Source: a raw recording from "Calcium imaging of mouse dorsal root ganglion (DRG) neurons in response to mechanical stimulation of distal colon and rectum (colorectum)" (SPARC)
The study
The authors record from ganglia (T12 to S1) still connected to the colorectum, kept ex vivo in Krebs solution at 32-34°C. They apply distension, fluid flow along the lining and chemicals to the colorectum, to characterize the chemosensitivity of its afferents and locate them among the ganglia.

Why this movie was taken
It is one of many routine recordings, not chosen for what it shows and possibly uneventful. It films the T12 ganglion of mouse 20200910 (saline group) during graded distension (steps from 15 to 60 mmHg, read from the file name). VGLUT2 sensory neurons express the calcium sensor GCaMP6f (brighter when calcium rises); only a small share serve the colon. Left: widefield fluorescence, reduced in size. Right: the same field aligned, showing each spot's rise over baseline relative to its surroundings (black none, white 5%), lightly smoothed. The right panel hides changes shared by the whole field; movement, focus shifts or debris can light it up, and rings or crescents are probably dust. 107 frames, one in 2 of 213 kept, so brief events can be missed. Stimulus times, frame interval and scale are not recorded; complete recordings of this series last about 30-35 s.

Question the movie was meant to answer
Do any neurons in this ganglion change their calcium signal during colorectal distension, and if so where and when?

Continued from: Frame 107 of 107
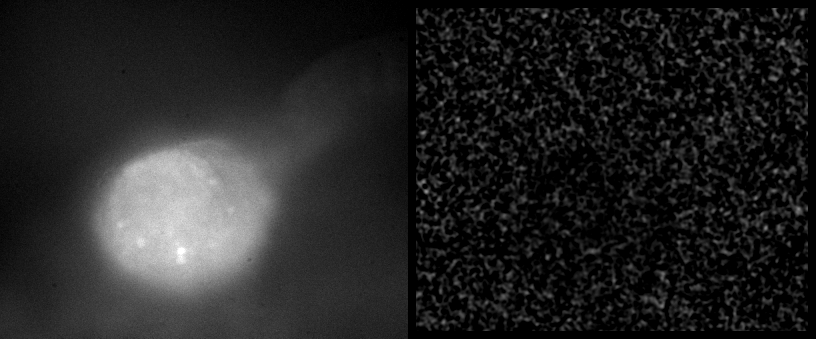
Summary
T12 sensory neurons are pseudounipolar, linking peripheral endings to the spinal cord. In the few serving the colorectum, stretch opens mechanosensitive channels. Spikes that invade the soma then admit calcium through voltage-gated channels, and GCaMP6f brightens.

Times assume a usual 30-35 s recording. The ganglion was displaced four times, each for about 13-14 kept frames (7-19, 25-38, 45-57, 62-75) and each slightly farther, returning to one resting position between. Dust stayed fixed, so the tissue moved. A second recording of this ganglion repeats the pattern at nearly the same frames. These are probably the four pressure steps pulling on the attached nerves. Jolts in frames 69, 71-73 and 75 moved dust and tissue together, so they are instrumental.

Most neurons stayed at baseline. A diffuse patch, well under 1%, appeared inside one margin at about frames 48-59; movement explains it best. During the fourth displacement, a soma-sized spot near the opposite margin rose by about 1% at frames 63-65, then slightly again from frame 71. It jumped to just over 2% at frame 75, stayed near 1.5-2% through frame 82, and was lost by frame 86. This is probably one neuron firing for about 3 s.

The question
The movie answers this partly. One neuron probably changed its calcium signal: it lies just inside the ganglion's margin, between the close pair and a dark speck. Its clear activity spans frames 75-85 (roughly 21-28 s), with a faint lead-in from frame 71 and a possible brief blip at 63-65. Frames 76 and 82 show it best; frames 70 and 87 are without it. The amplitude is small and dust lies nearby, but the signal ended while the ganglion was still, so dust or movement is an unlikely cause.

Pressure was not logged, so a link with distension is inferred. If the four displacements are the steps in rising order, no in-focus neuron answered the first three, and the responder began during the strongest. Its strong phase started at that step's end and outlasted it by about 3 s. Weak, deep or very brief responses could have been missed.

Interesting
1. The probable responder fits a high-threshold afferent with firing that outlasts stretch, or reacts to recoil or gut contraction; a spontaneous train is also possible. In other work, most mechanosensitive splanchnic colonic afferents are mesenteric or serosal fibres with noxious-range thresholds [PMC6288476]. I am fairly confident it is neuronal, and unsure of its trigger. The second recording of this ganglion, focused differently, shows no response at this place, so repeatability is untested. Repeated steps at one focus, with logged pressure and an undistended control, would separate these.

2. The ganglion's own displacement may serve as an unplanned record of the stimulus: four bouts, graded in size, resembling the four 5-s steps of earlier work [PMC6513768]. Confidence is moderate. Logging pressure alongside displacement would test it, and could recover timing in recordings without stimulus marks.

3. The bright spots barely changed throughout, though the close pair's core is too bright in this view to show small changes, and a sliver at its edge rose slightly late. They could be strongly expressing neurons, cells with sustained high calcium, or autofluorescent deposits; I cannot rank these. High-potassium depolarization would show whether they respond, calcium-independent excitation would help separate expression from calcium, and spectral imaging would identify autofluorescence.

